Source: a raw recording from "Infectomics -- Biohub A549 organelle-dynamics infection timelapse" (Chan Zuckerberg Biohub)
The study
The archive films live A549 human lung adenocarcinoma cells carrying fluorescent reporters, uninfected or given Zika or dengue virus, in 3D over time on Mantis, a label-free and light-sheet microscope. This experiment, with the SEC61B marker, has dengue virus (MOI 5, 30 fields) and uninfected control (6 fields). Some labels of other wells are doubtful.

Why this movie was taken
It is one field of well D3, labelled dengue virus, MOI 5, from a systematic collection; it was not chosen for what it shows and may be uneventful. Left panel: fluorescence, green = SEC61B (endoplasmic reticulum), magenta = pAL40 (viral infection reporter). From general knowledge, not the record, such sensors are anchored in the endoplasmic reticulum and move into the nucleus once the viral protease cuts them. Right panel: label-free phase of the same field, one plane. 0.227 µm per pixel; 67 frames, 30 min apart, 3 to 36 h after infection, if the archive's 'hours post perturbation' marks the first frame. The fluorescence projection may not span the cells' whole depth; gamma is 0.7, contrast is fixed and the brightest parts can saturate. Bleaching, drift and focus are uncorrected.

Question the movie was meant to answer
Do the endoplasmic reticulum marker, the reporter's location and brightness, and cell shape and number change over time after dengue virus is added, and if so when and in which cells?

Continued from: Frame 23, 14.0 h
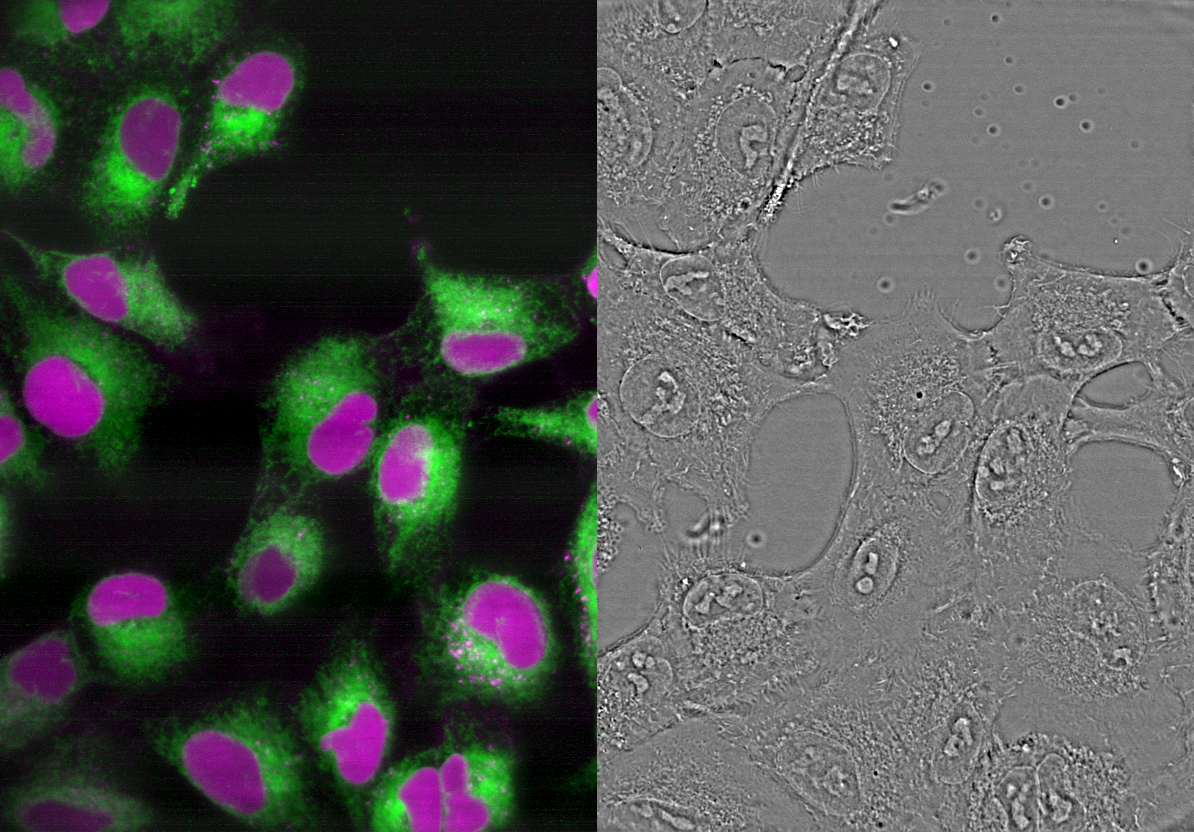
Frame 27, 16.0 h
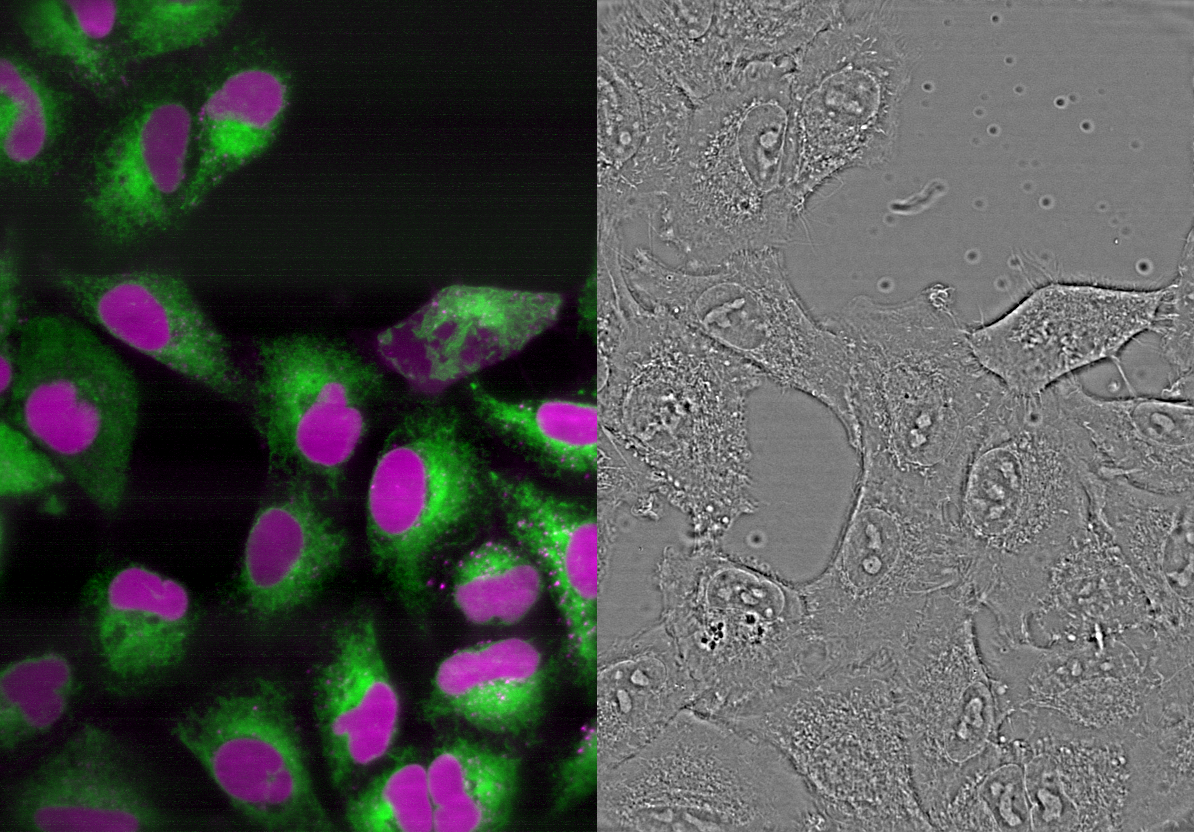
The lower-right cell divides, and a second cell appears to enter mitosis. At 15 h the lower-right cell is a pinched dumbbell held by retraction fibres, with pAL40 spread through both halves and no bright nucleus. By 15.5 h two daughters have reformed pAL40-filled nuclei and shared the puncta. Refilling this fast implies an importable, soluble pool, consistent with reporter cleaved before division, though not proof of infection. The cell above the bridging cell's neighbour contracts by 16 h; its nuclear boundary disappears, pAL40 disperses and SEC61B forms coarse patches, suggesting envelope breakdown rather than reporter export.

The small cell below the bridging cell now shows a modest nuclear rise as its cytoplasmic haze fades, perhaps late cleavage. The neighbour's nucleus clears as ER moves off it.

The first marked ER change comes in the pAL40-rich cell that was first to import its reporter, now left of the oval gap: its SEC61B turns fainter, smooth and diffuse from 15 h, and its nuclear pAL40 falls by about a quarter by 16 h without the nucleus enlarging. Loss or slower supply of reporter could explain this. The cell below the gap gains dark phase granules and ER-free spots, perhaps vacuoles or lipid droplets. Infection or stress could cause either change.

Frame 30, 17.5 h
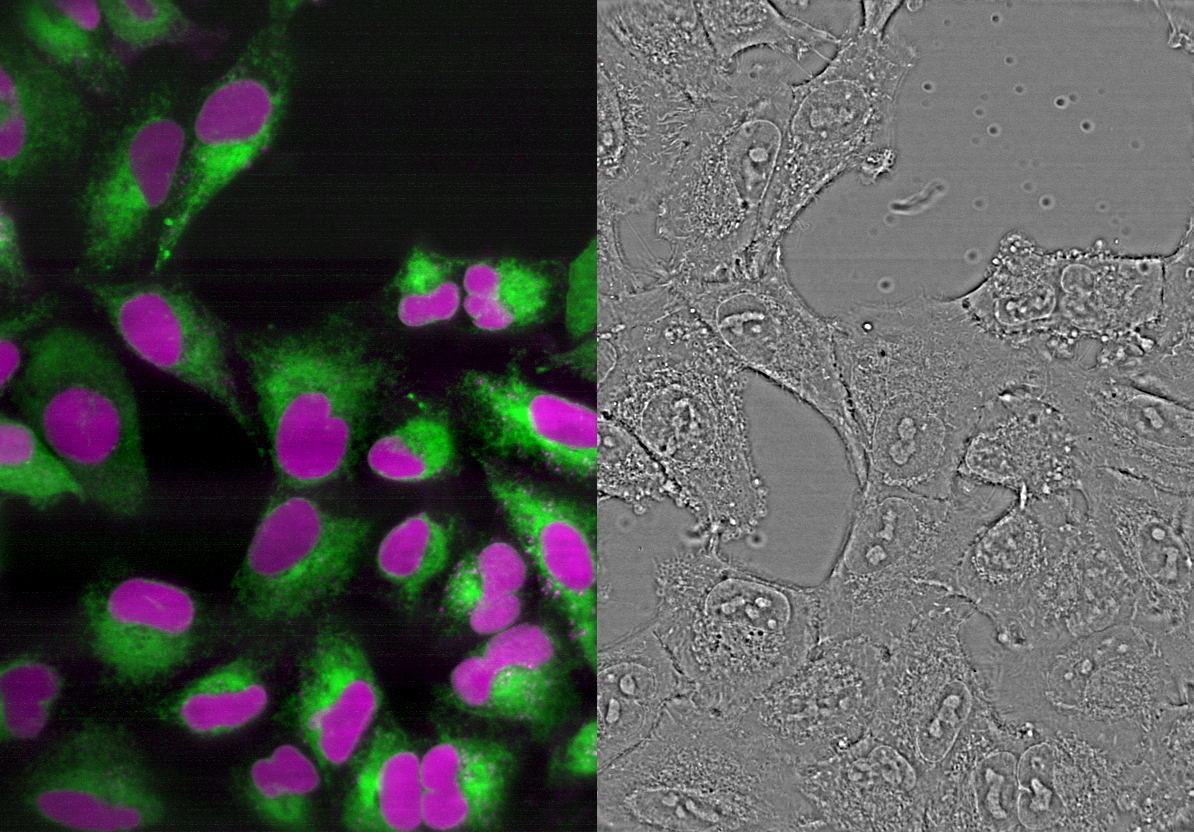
At least three cells complete mitosis, so cells already carrying nuclear pAL40 can still divide. The contracted upper-right cell is two separating daughters by 16.5 h, confirming the suspected envelope breakdown; pAL40 gathers in small central nuclei and fills larger, lobed ones by 17 h. A flat lower cell is a pinched dumbbell at 16.5 h and two daughters by 17 h. The bridging cell's neighbour rounds up at 17 h with a metaphase-like plate, SEC61B membranes ringing an ER-free centre and pAL40 dispersed, and is two daughters by 17.5 h. A top-edge cell also rounds at 17 h and probably divides.

All had bright nuclei beforehand, so refilling most likely reflects re-import of soluble reporter, not fresh cleavage. In a field from a control-like well of doubtful label, a reporter-bearing cell divides and its daughters' nuclei stay poor in pAL40, so division alone does not load the nucleus.

The earlier lower-right daughters develop deeply lobed nuclei, of unknown cause. The diffuse-ER cell keeps losing nuclear pAL40, to about 60% of its 15 h level by 17 h, while the bridging cell's nucleus dims far less, so bleaching alone does not explain it. The dark granules below the gap fade, so they were transient or focus-dependent. No death is visible.

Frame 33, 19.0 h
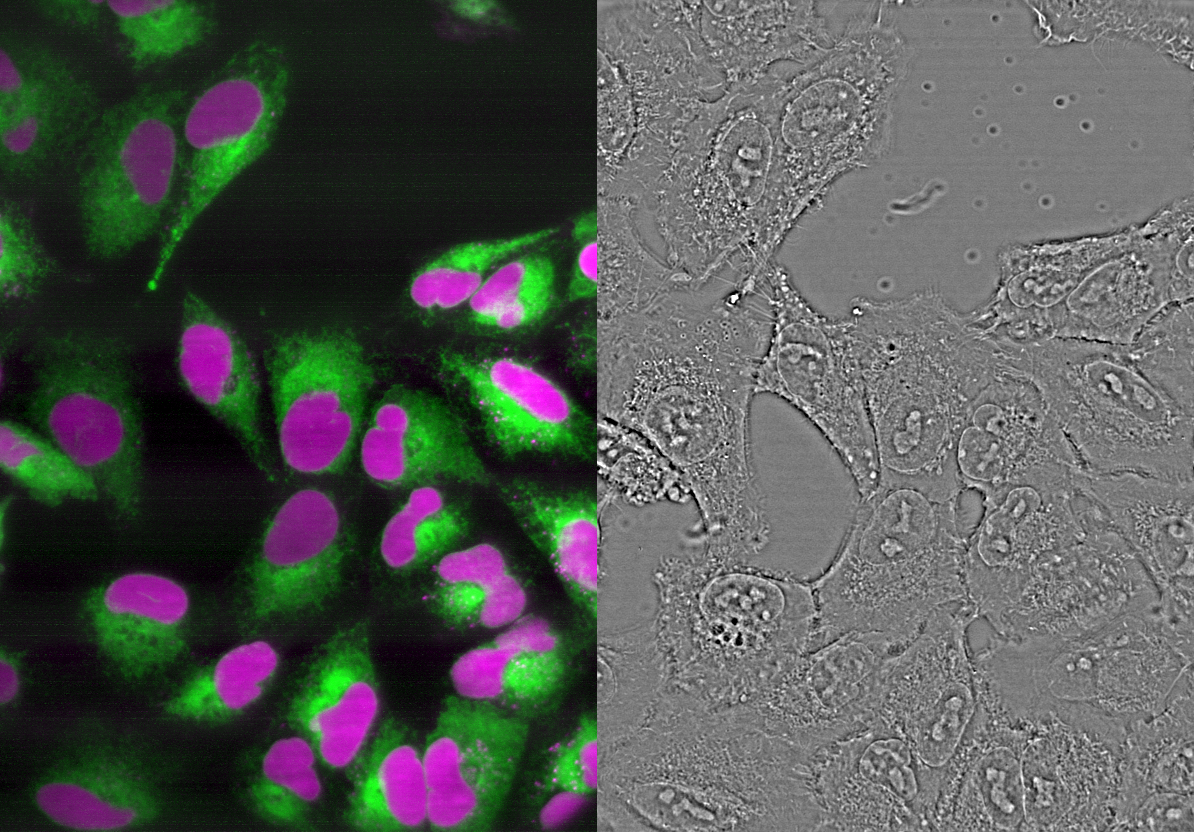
The newly divided cells are rebuilding their interphase shape, and no further mitosis or death is visible. In the bridging neighbour's daughters, ER spreads from compact caps into wider networks. Their nuclei bend around dense ER by 18 h and at least one is strongly lobed by 19 h, still filled with pAL40. Daughters from three separate divisions now share this shape, while many undivided cells with nuclear pAL40 keep oval nuclei, so exit from mitosis seems to be when the shape is set, perhaps as envelopes reassemble around crowded membranes. Infection may add to it: in a field from a control-like well of doubtful label, where pAL40 stays out of nuclei, daughters show oval or only shallowly bent nuclei. The upper-right pair loses its blebs by 18 h and flattens, extending an ER-filled process.

The narrow cell that slid in from the left edge pulls back its upper end, leaving retraction fibres by 18.5 h. Its nucleus stays bright in pAL40, as in most cells, although the diffuse-ER cell beside it has lost about half of its nuclear signal since 15 h. The uppermost right-hand cell's nucleus brightens further, yet its puncta persist.

Below the gap, dark phase granules return by 18.5 h and increase, with ER-free spots, so their earlier disappearance was temporary. Lipid droplets or vacuoles are possible; infection, stress or focus could contribute.

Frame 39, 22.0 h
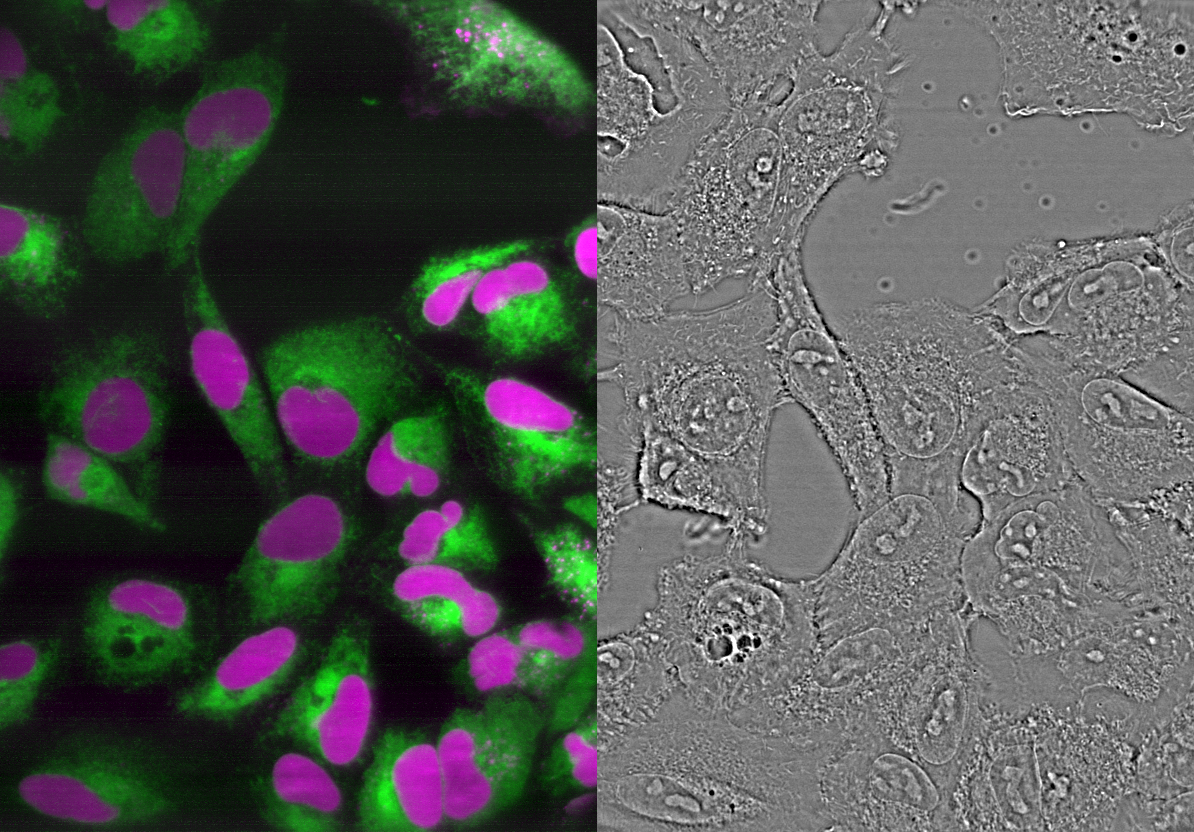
The cell below the gap is developing true vacuoles. Its dark granules merge or swell from 19.5 h into a few larger spheres, which exclude SEC61B and pAL40 and lie against the nucleus by 22 h. Their persistence in both channels argues against a focus effect. Dark phase contrast leans toward fluid-filled endolysosomal vacuoles over lipid droplets, but the cause, infection or stress, is unknown.

The ER itself condenses in the small spindle cell below the diffuse-ER cell: from about 21.5 h its SEC61B gathers into a sharp sphere some 7 µm across beside the nucleus. In other work, Zika virus packs central ER into dense tubular matrices at replication sites (PMC7708840), so this could be virus-remodelled ER, though a stress-induced ER whorl would look similar.

Postmitotic nuclear shape splits. The upper-right daughters' nuclei smooth into ovals from 20 h, whereas the bridging neighbour's daughters stay lobed, one folding into a V around its dense ER by 22 h. Mechanical crowding could sustain this.

The upper cell retracts its tail by 20 h as the narrow cell extends a thin ER-filled process toward it. In the upper pair, SEC61B becomes fainter and smoother and nuclear pAL40 dims by about a third, while the bridging cell's nucleus holds steady, so bleaching alone cannot explain it.

A broad cell enters at upper right with many cytoplasmic pAL40 puncta, but its nucleus is out of view. No division or death is visible.

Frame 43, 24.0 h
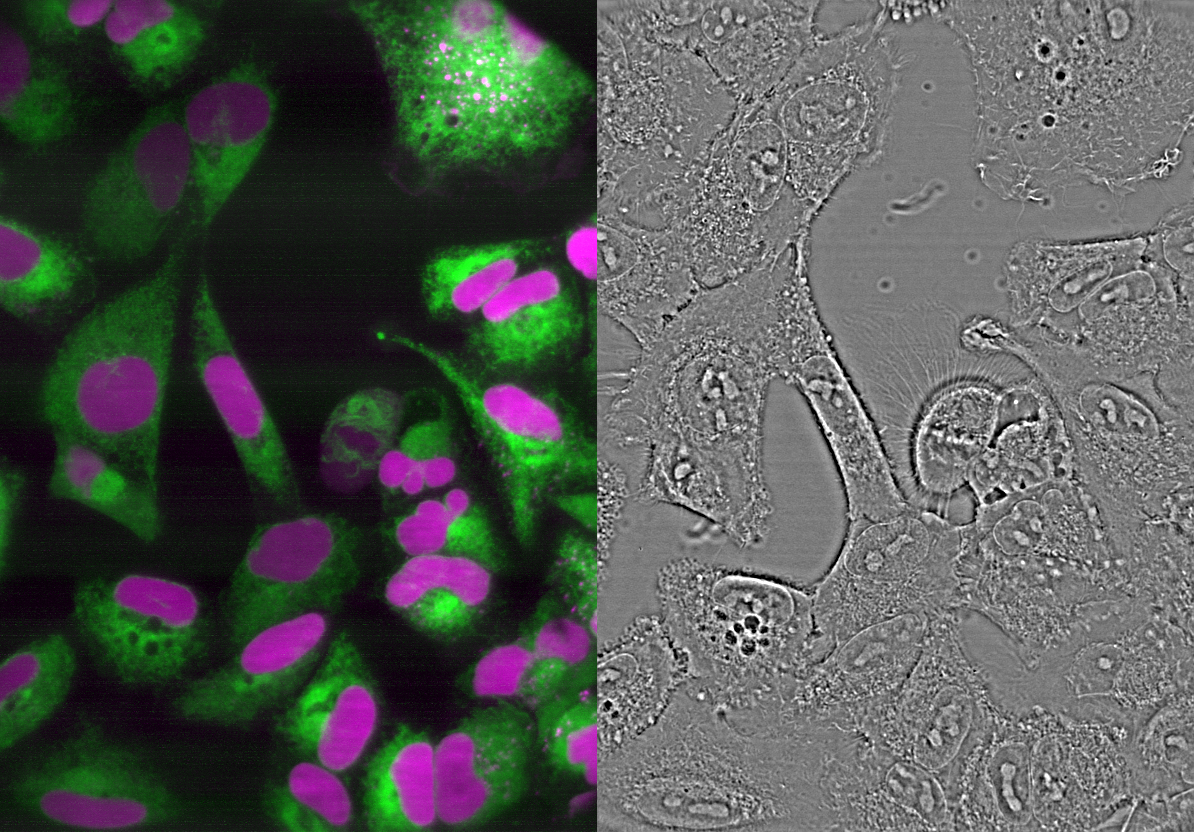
The bridging cell, broad and flat beside the narrow left-edge arrival, probably enters mitosis. Its nucleus holds pAL40 through 23 h. By 23.5 h the reporter has spread into the cytoplasm and SEC61B-lined membranes cross the nuclear region, consistent with envelope breakdown. By 24 h it has rounded up, held by radiating retraction fibres, with an ER-poor centre and a plate-like band in phase. Nuclear rupture in a dying cell could also release pAL40, so daughters would settle it.

The lobed-nucleus daughter next to it contracts from 23.5 h. Its nucleus folds further, and an ER-free compartment rimmed by SEC61B appears, either a vacuole or a bleb; stress is likely, but pAL40 stays nuclear. The cell to its right pulls its ER into a long, thin process, probably as its margin retracts.

Below the gap, the vacuoles become smaller and more numerous, so they are dynamic. The spindle cell keeps its compact SEC61B sphere. The broad upper-right cell brings at least one modestly pAL40-positive nucleus into view but keeps abundant puncta, leaving cleavage uncertain.

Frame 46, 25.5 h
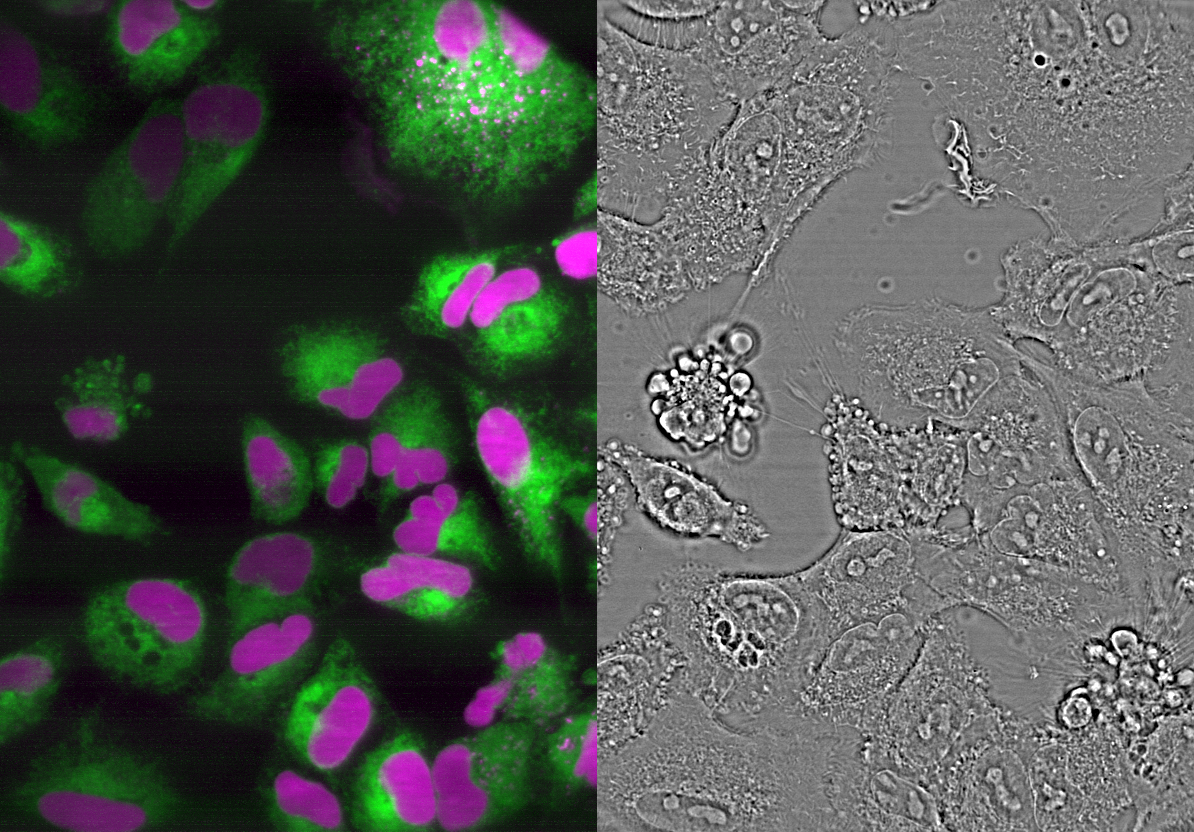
Cell death becomes visible for the first time, while the suspected mitosis completes. Left of the oval gap, the large diffuse-ER cell, which was the first to import its reporter, is still spread at 25 h but by 25.5 h has collapsed into a blebbed body: its nucleus shrinks yet keeps pAL40, and SEC61B membranes enter the blebs. At lower right, the lower daughter of the 15 h division also blebs; the lobes of its pAL40-filled nucleus condense into separate pieces either side of its ER. Both look apoptosis-like; virus-driven ER stress is plausible, but the cause is unproven.

The rounded bridging cell is two unequal daughters by 24.5 h, with pAL40 back in both nuclei by 25 h, ruling out death there. The adjacent lobed daughter loses its ER-free compartment and its ER spreads, so that contraction was reversible.

The narrow cell retracts from 24.5 h and becomes compact and blebbed, its nucleus shrinking but still pAL40-positive. This could be stress or early death, though blebbing here has reversed before. The spindle cell is left isolated below the collapsed one, still holding its dense SEC61B sphere.

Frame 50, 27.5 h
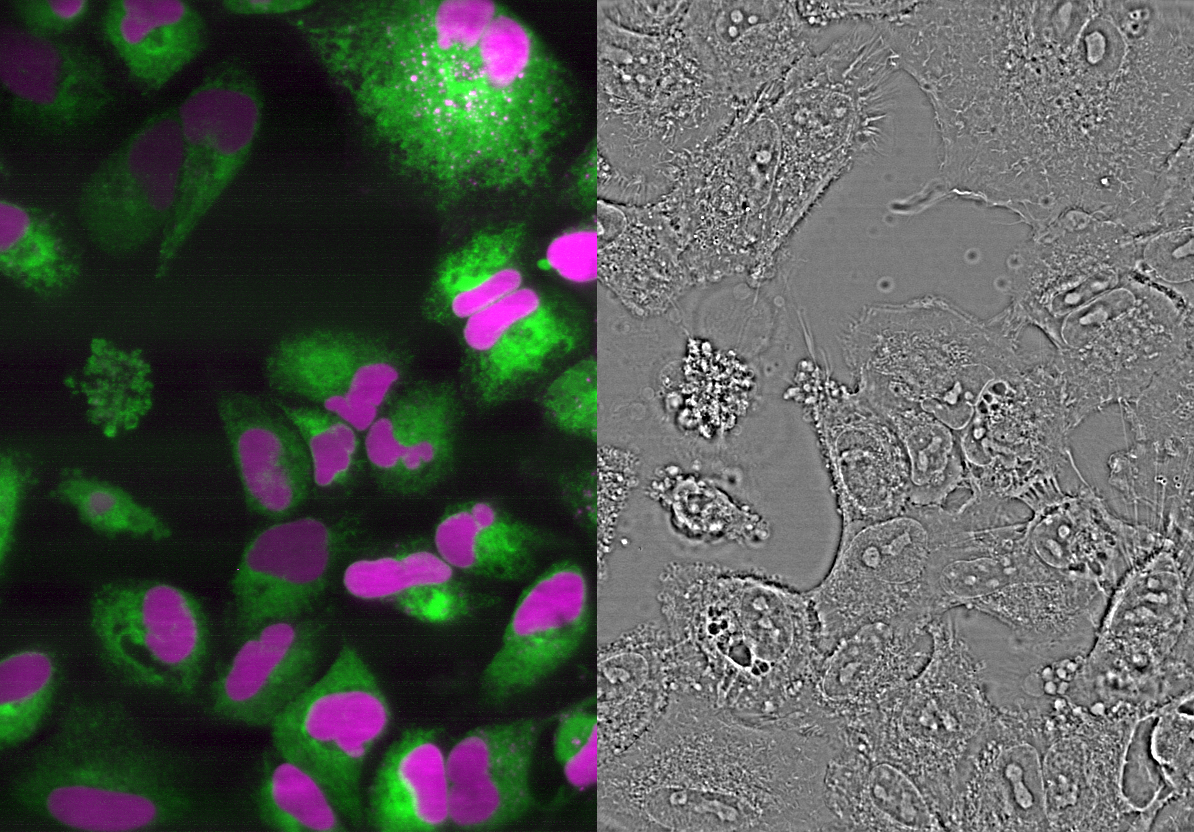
Two cells complete their deaths while neighbours recover and take over the space. The collapsed left-hand cell loses nearly all its nuclear pAL40 between 25.5 and 26 h, yet SEC61B stays in its blebs. Soluble reporter has probably leaked through ruptured membranes while ER-anchored protein remains; pale balloon-like spheres beside it at 27 h fit secondary necrosis. The lower-right daughter shrinks to condensed pAL40 pieces at 26 h, then scattered debris. The large cell above it contracts and moves into the vacated area by 27.5 h. Whether it engulfs any debris is unclear.

The blebbed group around the narrow cell smooths and respreads from 26.5 h with nuclear pAL40 retained, so its contraction was not death. The spindle cell below the dead left-hand cell instead shrinks and roughens, its dense SEC61B sphere becomes smaller and less distinct, and its nucleus dims, making it a possible next death.

Below the gap, vacuoles enlarge and appear to merge into a curved ER-free space around the nucleus. A lobed-nucleus daughter gains similar dark vesicles. The broad upper-right cell proves binucleate; its nuclei brighten to saturation as they come into full view, while most puncta persist. That is consistent with cleavage, though depth contributes and part of its pAL40 stays unreleased.

